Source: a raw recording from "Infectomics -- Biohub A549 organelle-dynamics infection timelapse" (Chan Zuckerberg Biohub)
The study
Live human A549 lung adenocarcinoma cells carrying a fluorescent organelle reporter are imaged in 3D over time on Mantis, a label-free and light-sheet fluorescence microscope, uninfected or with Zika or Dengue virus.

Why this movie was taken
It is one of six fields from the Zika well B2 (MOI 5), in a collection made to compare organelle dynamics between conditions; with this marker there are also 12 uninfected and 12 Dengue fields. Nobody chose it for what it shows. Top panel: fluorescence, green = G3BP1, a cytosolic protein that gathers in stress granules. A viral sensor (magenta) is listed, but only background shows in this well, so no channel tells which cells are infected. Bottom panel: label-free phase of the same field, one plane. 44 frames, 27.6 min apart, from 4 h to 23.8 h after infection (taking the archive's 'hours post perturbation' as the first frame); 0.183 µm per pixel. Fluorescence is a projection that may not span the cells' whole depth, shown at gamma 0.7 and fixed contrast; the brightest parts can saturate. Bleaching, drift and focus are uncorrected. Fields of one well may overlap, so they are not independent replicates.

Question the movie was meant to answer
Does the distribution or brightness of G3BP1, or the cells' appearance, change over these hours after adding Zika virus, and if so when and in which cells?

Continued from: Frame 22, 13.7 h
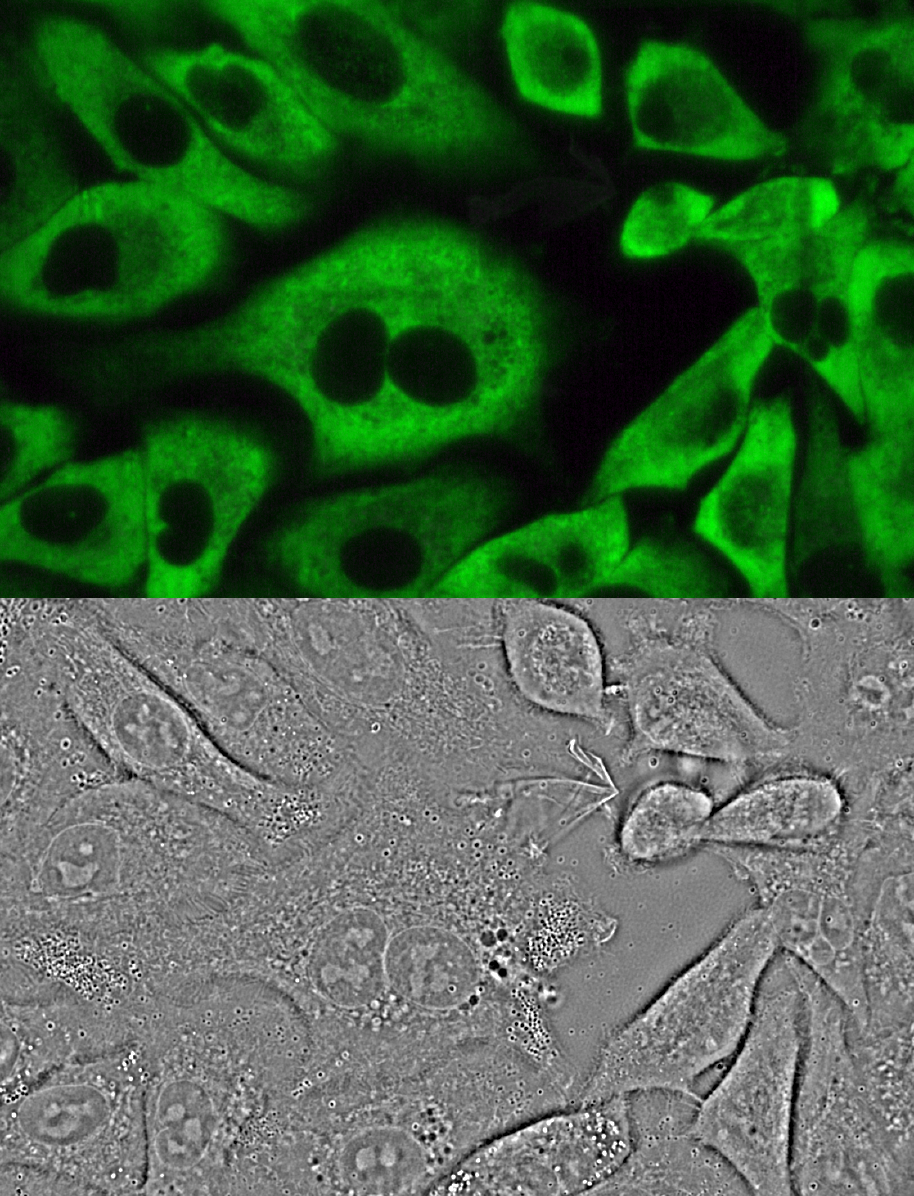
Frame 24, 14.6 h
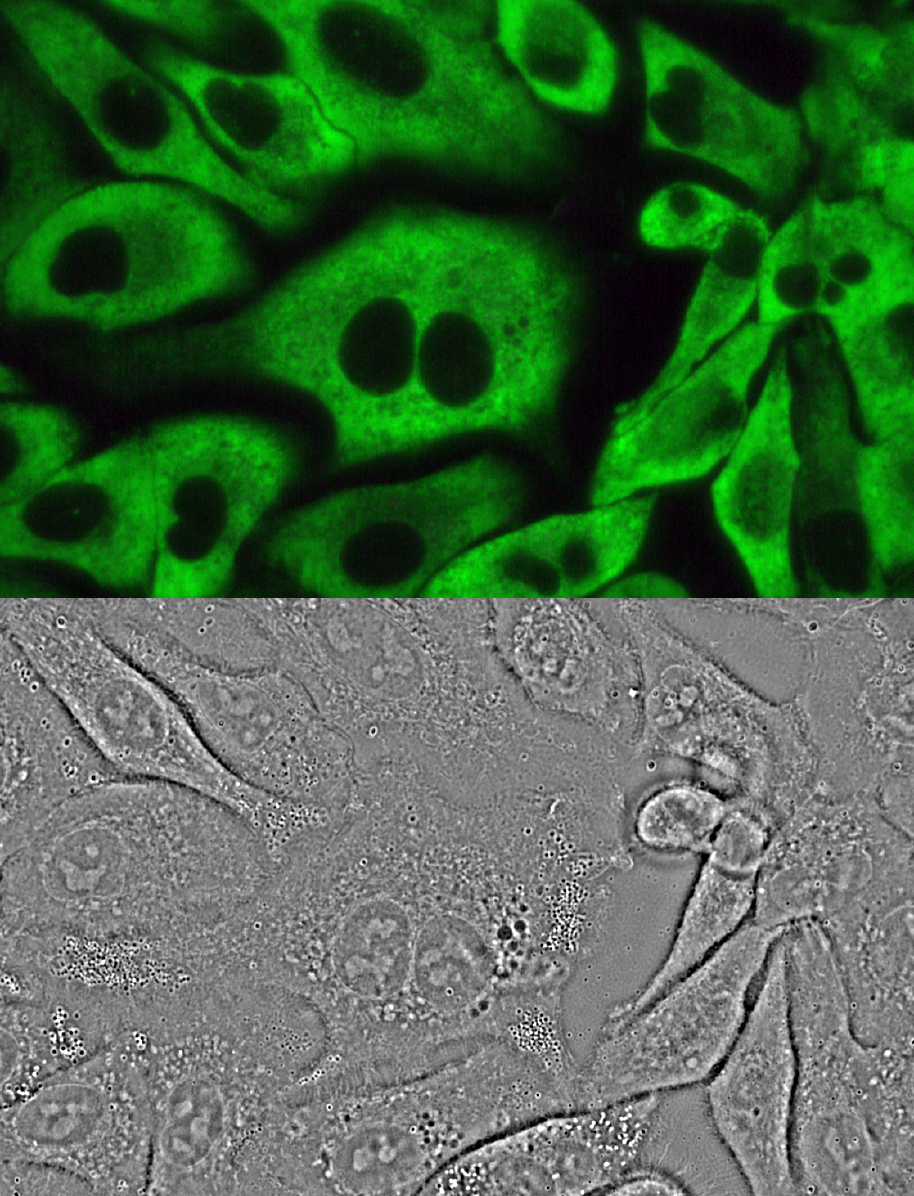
G3BP1 remains dissolved through 14.6 h, while the new daughters complete post-mitotic spreading. They flatten into broader cells, and their nuclei exclude the reporter more sharply, consistent with restored nuclear import and less overlying cytosol as they thin. The right daughter's nucleus looks lobed, perhaps from uneven reassembly.

Below them, the once-rounded cell and its newcomer stay in contact while trading shapes. At 14.1 h one points into the open space. By 14.6 h one is compact, while the other lies stretched along the older spindle cell. The half-hour gap leaves their identities uncertain, but both now show a G3BP1-free nucleus, so the rounded cell probably survived in interphase. Speckling at their contact, where cytosol squeezes past a nucleus, is too limited to call stress granules.

The cell with the lobed nucleus spreads where the newcomer had been. The binucleate cell's small vacuoles persist without clear progression. The stiff strands at 13.7 h vanish by 14.1 h; if they are those seen at 12.3 h, they may have been debris rather than cell sheet.

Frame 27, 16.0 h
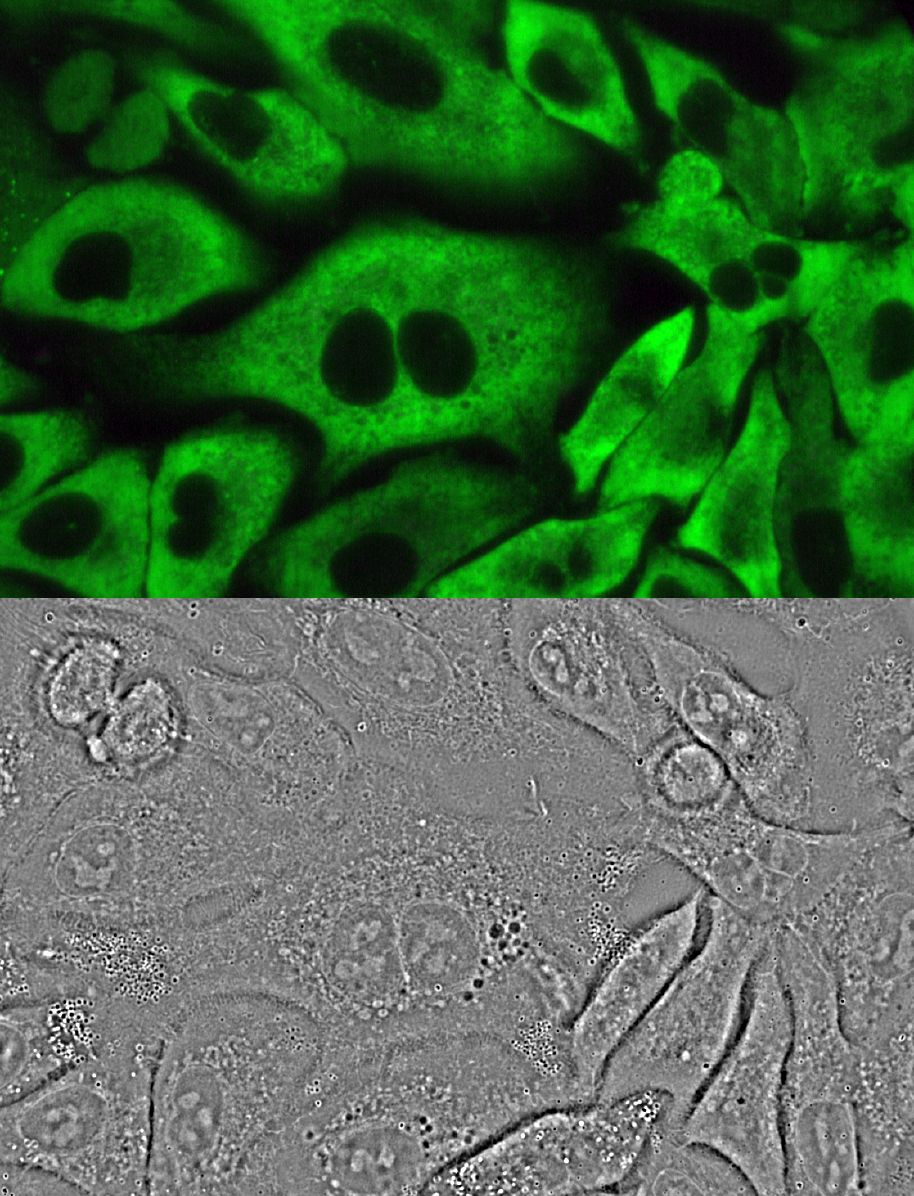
A second clear mitosis takes place: the long spindle cell at the upper left is still stretched at 15.1 h, has become an oval by 15.5 h, and is two round daughters by 16.0 h. Their nuclear gaps are missing, as expected before the envelopes rebuild, and their dimness probably means they rise beyond the imaged depth rather than losing G3BP1.

The contact pair on the right separates. The stretched partner pulls away by 15.1 h, leaving a small G3BP1-containing remnant at the contact, then shortens into a compact spindle. The lobed-nucleus cell reaches into the vacated space, and the compact partner meets its arm and rounds to about 10 µm, losing its nuclear gap. Dying, or perching on its neighbour, both fit, so my 14.6 h survival reading is less secure.

G3BP1 begins to condense in one cell. About eight compact puncta stand out at 16.0 h in the dim cell at the left edge, whose cytosol was smooth through 15.1 h; softer focus at 15.5 h could hide a slightly earlier start. They are probably the first stress granules here, though they need to persist. Elsewhere G3BP1 stays dissolved, and the binucleate cell's vacuolation does not progress.

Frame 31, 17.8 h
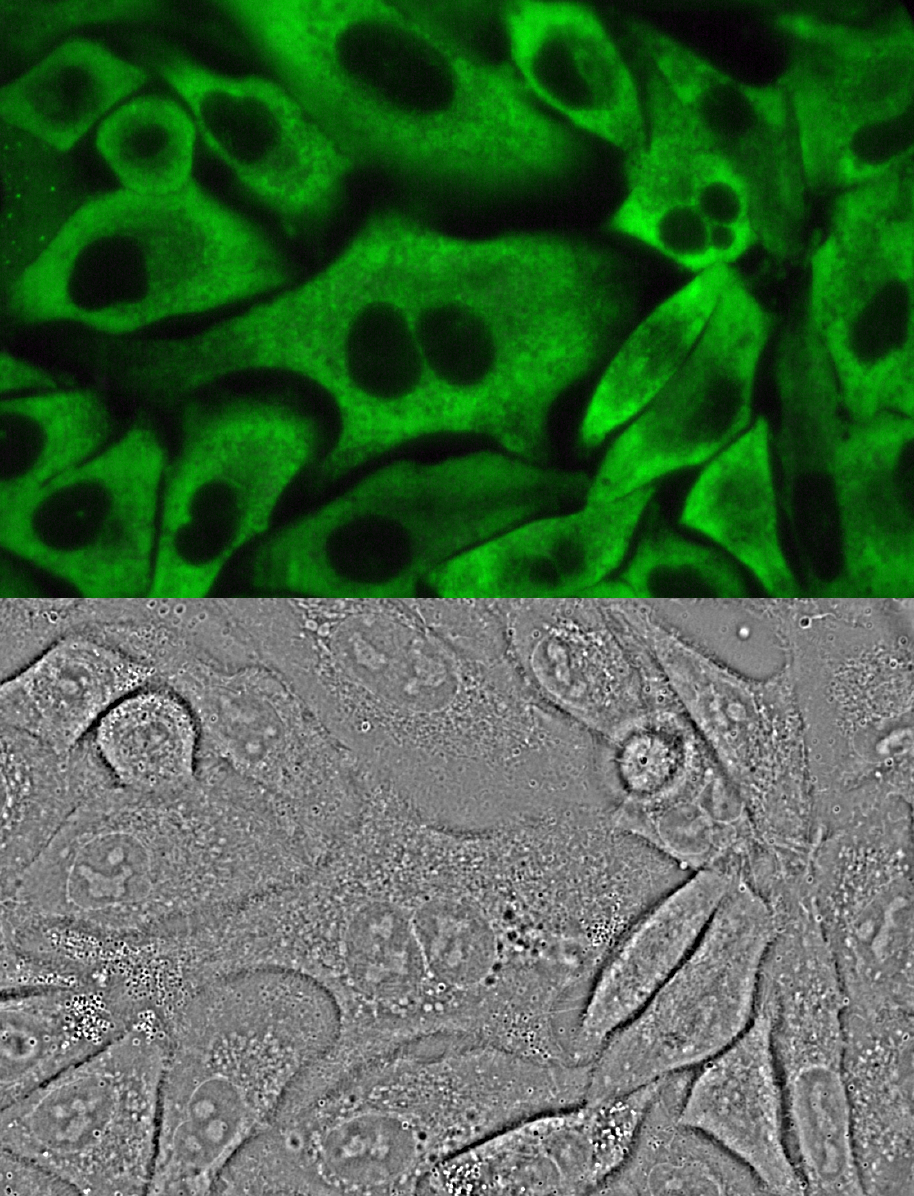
The upper-left pair re-enters interphase: small G3BP1-free centres appear by 16.4 h and enlarge as nuclei rebuild and again exclude the reporter. By 17.8 h one daughter has flattened into a polygon while its sister stays rounder, so they respread unevenly. Both brighten as they settle, supporting my view that their dimness reflected height, not G3BP1 loss.

The compact round cell on the lobed-nucleus cell fades into its neighbour's reporter from 17.4 h, yet persists in phase as a refractile ring with a granular interior. It could be dying and leaking cytosol, or perched above the imaged depth; engulfment is possible but unresolved. Fading alone cannot separate these, so its death remains a guess. The lobed-nucleus cell withdraws its right arm and rounds up around its three compartments, while the spindle cell loses its lower tail.

In the dim left-edge cell the puncta are present at every time point, and by 17.8 h the brightest stand out from the cytosol more strongly than at 16.0 h. Persistence and growth within one cell favour stress granules over debris. Elsewhere G3BP1 stays dissolved, and the binucleate cell's holes become less evident.

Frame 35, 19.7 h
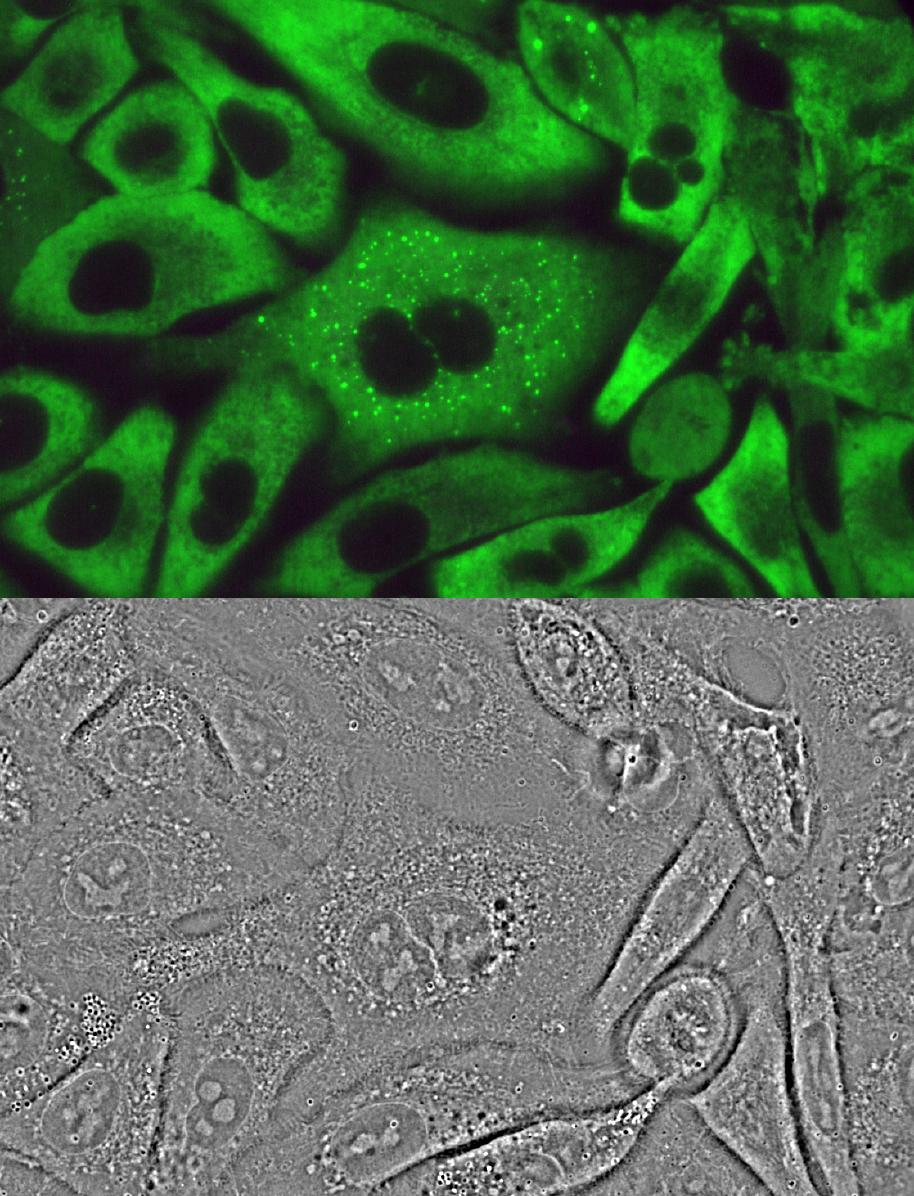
The stress-granule response spreads, cell by cell, beyond the left-edge cell, which keeps its puncta. The oval cell above the lobed-nucleus cell, a daughter of the 13.2 h division, condenses G3BP1 by 18.7 h. The binucleate cell follows: smooth at 18.7 h, it holds many tiny puncta by 19.2 h, then slightly fewer, larger and brighter ones by 19.7 h. This fits rapid nucleation on untranslated mRNA, then growth and fusion. Its cytosol dims about 15% in that last half-hour, but a granule-free neighbour dims about 10%, so depletion of the dissolved pool is not established.

The oval cell's sister takes another course: clear clefts open along its margin by 18.7 h and widen by 19.7 h as its granular cytoplasm draws inward, probably early vacuolation or retraction.

Neighbours stay smooth, which argues against a stress hitting all cells equally. In Zika-infected A549 cells PKR-dependent eIF2α phosphorylation rises after 12 h and peaks at 24 h (PMC10653888), so the timing fits infection, but infection is unmarked here.

The spindle cell's lower neighbour rounds into a sphere of about 15 µm at 19.7 h without a nuclear gap, probably entering mitosis. The small refractile cell blurs into a halo with a bright cleft over the lobed-nucleus cell, so its fate is unresolved.

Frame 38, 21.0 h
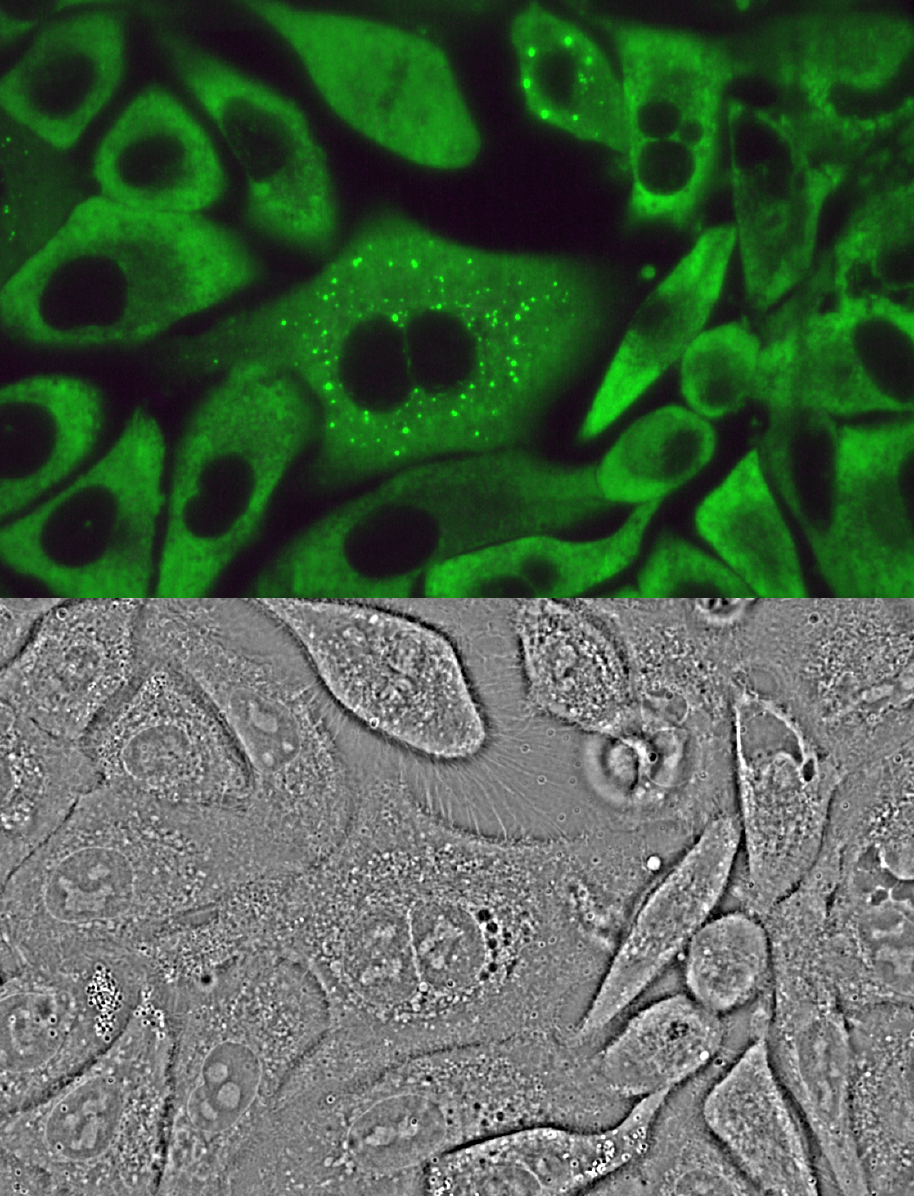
The stress-granule response is sustained and coarsening, but it still stays within the same few cells. In the oval cell, granules become fewer and larger around the nucleus by 21.0 h. The binucleate cell keeps its many bright granules, with fewer of the finest ones. Fusion and growth probably explain this, though exchange between granules and cytosol could contribute. The left-edge puncta persist. Over an hour of persistence suggests continuing translational stress rather than a brief pulse, but its trigger, viral or otherwise, is unknown.

The oval cell's sister vacuolates instead. By 20.1 h a phase-clear compartment roughly 10 µm across fills one end of it, excluding G3BP1 and bounded by a thin rim of cytosol, and it is still there at 21.0 h. A cell at the right edge opens smaller clear compartments over the same hours. Vacuolation follows Zika infection in several cell types (PMC9555206), but other stresses can cause it.

Granule-free neighbours keep cycling. The rounded sphere divides by 20.1 h into two blebbing daughters, confirming mitosis; both smooth by 20.6 h, and the lower one clearly regains a G3BP1-free nucleus by 21.0 h. The large upper cell, still spread at 20.6 h, retracts abruptly by 21.0 h, leaving radiating retraction fibres and losing its nuclear gap. It is probably in early mitosis; a faint central dark bar might be condensed chromosomes. Continued division does not show that these cells are uninfected.

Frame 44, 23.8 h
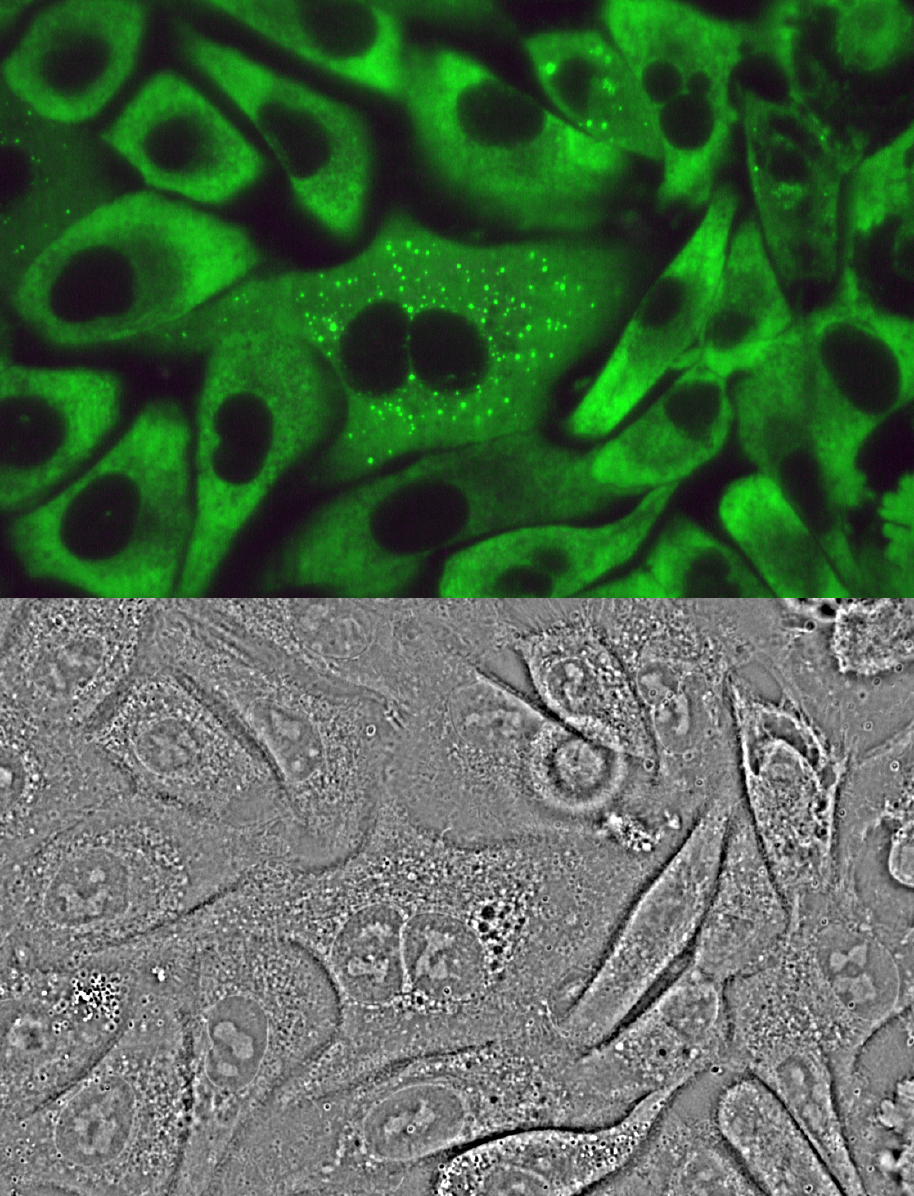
The stress response stays sustained but selective to the end. The binucleate cell keeps its granules and gains some, with slightly more large ones by 23.3 h, while its cytosol returns to its 18.7 h brightness; the earlier dimming was therefore not lasting depletion of dissolved G3BP1. The oval cell retains its larger granules. At the left edge, the puncta now clearly sit in a dim cell around a G3BP1-free nucleus. The oval cell's vacuolated sister also gains many small puncta and a brighter patch within its granular cytoplasm by 22.0 h, as its large compartment becomes divided into several. One division thus produced two stressed daughters, perhaps sharing a cause. A cell at the lower right gains puncta at 21.5 h that look fewer and larger by 22.9 h, then largely fade. By 23.8 h a gap and a lobed, blebbing edge appear there. If it is the same cell, it may be dying or rounding, and nothing shows that granules caused this.

The small refractile cell is back in view from 21.5 h as an intact, speckled sphere of about 8–10 µm, so it neither burst nor was visibly engulfed.

The large upper cell divides by 21.5 h, confirming mitosis. Its lower daughter regains a G3BP1-free nucleus by 22.0 h and spreads into the open space. The previous daughter pair also flattens in interphase.

Late, cell-by-cell onset alongside cycling, granule-free neighbours fits uneven infection or antiviral sensing, but unmarked virus leaves other stresses possible.

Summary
G3BP1 is a reserve of RNA-binding protein that stays dissolved while translation runs and condenses with untranslated mRNA when stress stalls initiation. Until about 15.5 h it remains smooth in the cytosol and out of nuclei, while these A549 cells migrate, remodel adhesions and grow more crowded. Four clear divisions occur (daughters at 13.2, 16.0, 20.1 and 21.5 h), and reporter exclusion returns as nuclei rebuild.

Puncta appear in a dim left-edge cell by 16.0 h, persist and brighten. The oval upper cell forms granules by 18.7 h. The binucleate cell switches between 18.7 and 19.2 h, and its granules then grow. A lower-right cell holds puncta from 21.5 h, then loses most. The oval cell's sister, born at 13.2 h, opens clear clefts by 18.7 h, holds a large vacuole-like compartment by 20.1 h and gains puncta by 22.0 h. At 23.8 h granules remain among smooth neighbours, so the response is selective and lasts for hours. Vacuole-like bodies in the binucleate cell fluctuate without clear progression.

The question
G3BP1 distribution clearly changes, late and in a minority of cells: compare the smooth cytosol at 4.0–13.7 h with 16.0 h (left-edge cell), 18.7 h (oval cell), 19.2–19.7 h (binucleate cell), 22.0 h (vacuolated sister) and 23.8 h. A fall in dissolved G3BP1 is not established: the binucleate cell's cytosol dims at 19.7–21.0 h, when a granule-free neighbour also dims, and recovers by 23.3 h while its granules persist. Other brightness changes cannot be separated from thickness, focus or bleaching. Appearance changes through division, crowding, rounding, late vacuolation and blebbing.

Three uninfected fields scored the same way never develop a granule population; one rounded cell shows a few faint specks at the end, and sampled phase frames show no comparable vacuolated cell. A second Zika field of this well gains granule-bearing cells, one by about 16.4 h and another at 18.7–19.2 h, and vacuolated cells late; a third has a late vacuolated cell. In Zika-infected A549 cells, PKR-dependent eIF2α phosphorylation rises after 12 h and peaks at 24 h (PMC10653888). Timing and controls therefore favour a virus-linked response, but the fields come from one well per condition and infected cells are unmarked, so cause is not shown cell by cell. The Dengue fields were not compared.

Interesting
1. Granules do not favour the strongest reporter cells. The left-edge cell is among the dimmest, and many brighter neighbours stay smooth. This argues against overexpression alone driving condensation and suggests differences in upstream signalling. I am moderately confident, since thickness affects brightness. Staining for viral RNA, phospho-eIF2α and PKR activity, plus PKR knockout, would test it.

2. Both daughters of the 13.2 h division become abnormal from 18.7 h, one with granules, the other with vacuoles and then puncta. They may have inherited the same infection and diverged in outcome, since Zika infection causes ER-derived vacuolation and paraptosis-like death in other cell types (PMC9555206). The lineage and appearance are clear, the cause is not. ER and viral-protein staining with a death dye, and scoring of more sister pairs, would help.

3. A tiny G3BP1 speck lies within the nuclear area of one lower-left cell throughout 12.7–23.8 h. Similar specks occur in uninfected nuclei, so it is probably unrelated to virus. It could be cytosol in a nuclear-envelope fold or a nuclear condensate. Lamin labelling in 3D, then photobleaching, would distinguish these.

